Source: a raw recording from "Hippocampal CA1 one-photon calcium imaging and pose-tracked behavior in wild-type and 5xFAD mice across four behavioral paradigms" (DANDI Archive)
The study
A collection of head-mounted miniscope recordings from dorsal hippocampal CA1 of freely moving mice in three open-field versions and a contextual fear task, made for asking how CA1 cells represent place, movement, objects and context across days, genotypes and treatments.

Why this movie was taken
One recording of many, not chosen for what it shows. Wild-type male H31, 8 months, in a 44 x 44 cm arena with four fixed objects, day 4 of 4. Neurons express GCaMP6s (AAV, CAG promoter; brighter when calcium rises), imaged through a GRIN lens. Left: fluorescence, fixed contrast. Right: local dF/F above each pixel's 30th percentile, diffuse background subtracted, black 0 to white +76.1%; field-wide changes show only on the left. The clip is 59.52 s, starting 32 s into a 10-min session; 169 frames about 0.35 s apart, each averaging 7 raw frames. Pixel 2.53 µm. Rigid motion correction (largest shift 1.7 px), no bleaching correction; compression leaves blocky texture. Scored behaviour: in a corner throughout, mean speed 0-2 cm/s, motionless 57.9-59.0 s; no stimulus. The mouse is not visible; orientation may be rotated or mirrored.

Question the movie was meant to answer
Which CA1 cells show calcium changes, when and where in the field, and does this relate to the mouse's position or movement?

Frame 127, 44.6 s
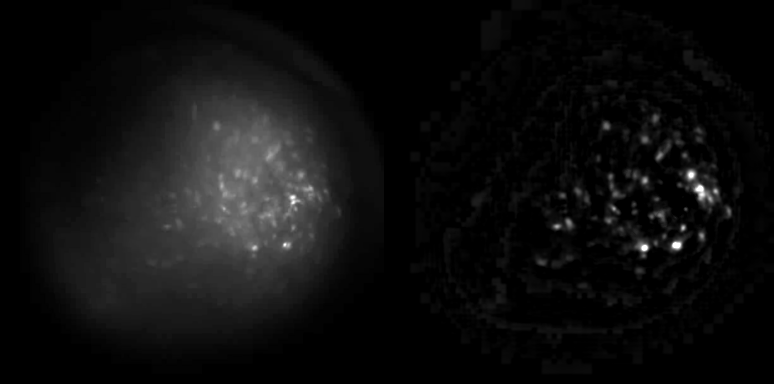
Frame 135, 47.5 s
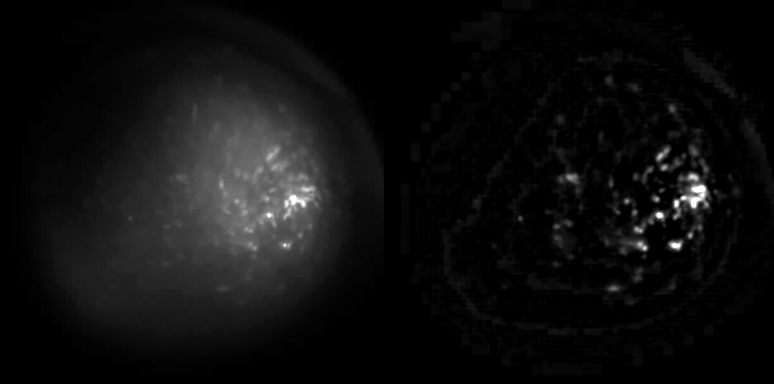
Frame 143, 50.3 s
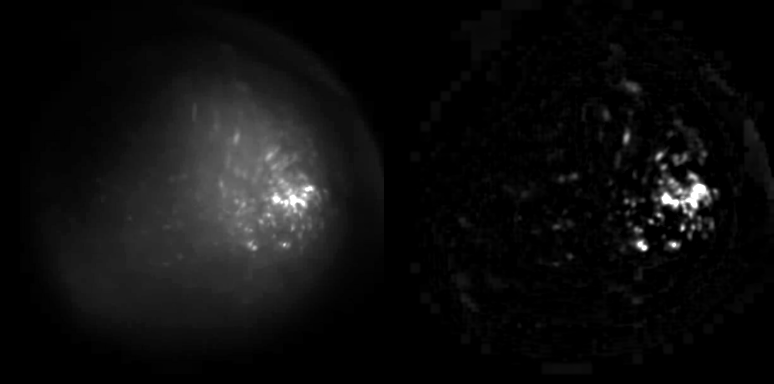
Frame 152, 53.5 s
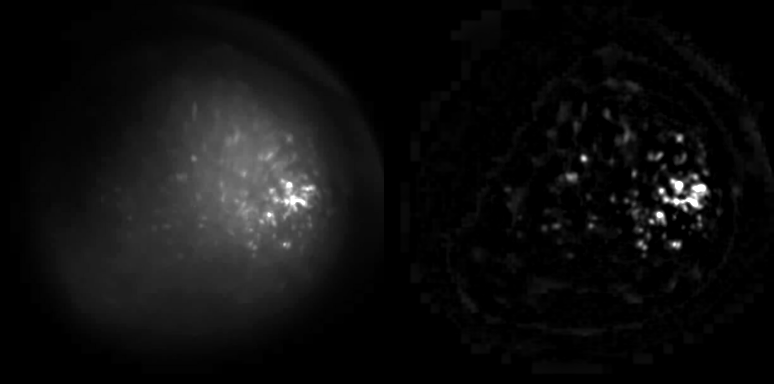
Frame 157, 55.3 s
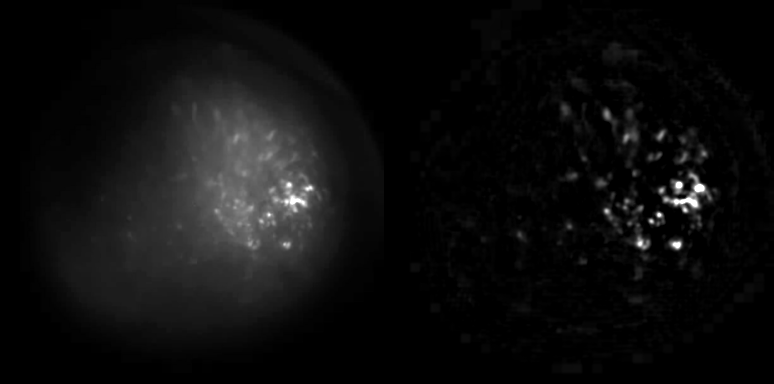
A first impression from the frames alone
Contiguous, saturating recruitment for about 5 s that spreads inward: possible calcium micro-wave rather than ordinary assembly firing. Seen: edge cells become bright together at 47.5 s, merge by 49.2 s, and touching inner-side neighbours join by 50.3 s. The block stays above the display limit to about 52.4 s, then breaks up slowly. Unlike earlier events, it fills a continuous patch instead of picking scattered cells, and it far outlasts the roughly 2 s halving of isolated signals. Known: ripples last about 0.1 s and recruit spatially intermixed cells. Slow, spatially confined calcium micro-waves have been reported in hippocampus after viral GCaMP expression under the synapsin promoter. Inference: this could be a related aberrant event under CAG, local hyperexcitability, or a run of shared bursts blurred by one-photon glow. It matters because such events would contaminate assembly and place analyses.

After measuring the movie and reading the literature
Bright CA1 patch lit piecemeal, no wave detected
For about 7 seconds a small patch of neighbouring hippocampal cells in one mouse became very bright, but it began with a third of the responding cells rising together and the rest joining in no detectable spatial order, which fits overlapping cell activity blurred by the microscope better than a slow wave spreading inward.

Late in this clip a patch of CA1 in a slow-moving mouse in a corner becomes much brighter than anything else. The first reader saw it fill, spread inward and last for seconds, and asked whether it was a calcium micro-wave.

The bright patch is real, as one event in one of six movies. Its mean rises from about 93 to 168 display units, against an earlier maximum of 116, and its local rise of 0.99 is three times the next separate event. Drift and focus do not explain it. At most 28% of the patch is clipped.

An inward wave was not found. Of 49 local sources, 30 jump during the event and 19 do not. Their onset order is unrelated to the inward direction (rho 0.20, p 0.29), and separation does not predict delay (rho 0.06, p 0.19). Distance from the edge comes closest (rho 0.33, p 0.07). All trends have the sign a spread would give, so a weak one is possible. Simulated waves of 5-15 µm/s would have been detected in at least 94% of runs; a noisy 25 µm/s wave in only 61-77%.

The patch mean climbs in four jumps whose centres move right, left and back. I first read these as four shared bursts. The test supports only the first: 10 of 30 responding sources start together at 47.5 s. Later onsets are no more synchronous than shuffled ones (p 0.50). Ten distant cells also join that first onset. Thirteen sources jump more than once, and the whole patch then halves in 1.8 s, like isolated transients, though some single cells stay bright longer.

The processing contributes to the appearance. One-photon imaging projects cells at different depths onto one plane and adds a halo. The display limit fuses bright neighbours. Averaging seven raw frames hides order faster than 0.35 s, so a very fast spread inside the first onset could look synchronous. The 60 s excerpt cannot show whether the event recurs.

My best account, about 65%, is overlapping activity of many separate cells in a bright, dense cluster, started by one synchronous onset. Local hyperexcitability remains at about 22%, because the concentration is exceptional and no field potential was recorded. A published-type microwave (PMC11265795, 5-25 µm/s, 200-300 µm) is about 8%. The cause is untested. The same mouse on day 3 has a weaker cluster elsewhere; four movies of three other mice have nothing comparable. The record does not mention such events, and no paper was found.

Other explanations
(a) Local hyperexcitability or interictal-like focus under strong viral expression, about 22%. For: exceptional local concentration, synchronous onset, same site active earlier, some cells with plateaus. Against: 10 far ROIs join at f135, 19 of 49 local sources stay without a jump, later onsets not synchronous. Needs LFP; cannot be run. 
(b) Published-type micro-wave, about 8%. For: CA1, AAV GCaMP6s at ~1e13 vg/mL, seconds-long, plateau in some cells, weak positive (non-significant) onset trends; a noisy 25 µm/s wave could be missed in 23-39% of runs. Against: no significant distance-delay order, reversing centroid, ~115 µm rather than 200-300 µm. 
(c) Mainly optical or processing artefact, about 5%. Against: shift <1 px, steady off-patch contrast, many separate time courses. Glow and display limits do create the solid look.

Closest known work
Nearest, PMC11265795 (opened passages): AAV-synapsin GCaMP calcium microwaves in CA1/CA3. Same: CA1, AAV GCaMP6s at about 1e13 vg/mL, confined, seconds long, plateau-like cells. Differs: 5-25 µm/s progression, 200-300 µm, two-photon; here ~115 µm, no detected progression, CAG promoter, one-photon. The search for CAG found nothing in its text. 
PMC5604087 (opened passages): epileptiform events in GCaMP6 transgenic cortex. Same indicator-related concern; differs in being brief, spatially broad, in transgenic lines. 
PMC12933062 (opened passages): no nearest-neighbour clustering of CA1 place cells in two-photon data; mentions earlier one-photon reports of clusters and bleed-through. Differs in measuring place tuning. 
PMC12517686 (listing only): synchronous CA1 ensembles by voltage imaging. 
PMC9087744, PMC6418290 (listing only): hippocampal seizure calcium signals in induced models. 
What is left as new: one unusually concentrated local event in one wild-type CAG-GCaMP6s mouse, cause unknown.

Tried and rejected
Rejected: focus or lateral drift; duplicate frames; whole-field brightening (rest of field -0.7 to +1.2 at the steps, patch up to +26); a smooth inward wave at 5-15 µm/s. My own first reading, four synchronous bursts, is withdrawn: only the first passes. The 30 of 48 onsets in the eight step frames (19 expected) is post hoc, since those frames were chosen from the same signal. 
Inconclusive: participant clustering, p 0.05-0.98 in event frames except f152 p 0.02; sparse-source fits, because isolated-cell controls fitted poorly; within-step gradients, strongest -0.61 with y at f140 and -0.47 with x at f149, so order inside a step is not excluded. 
Limits: 13 of 49 sources clip in f133-156, 0.35 s frames, no source extraction, no LFP, one event.

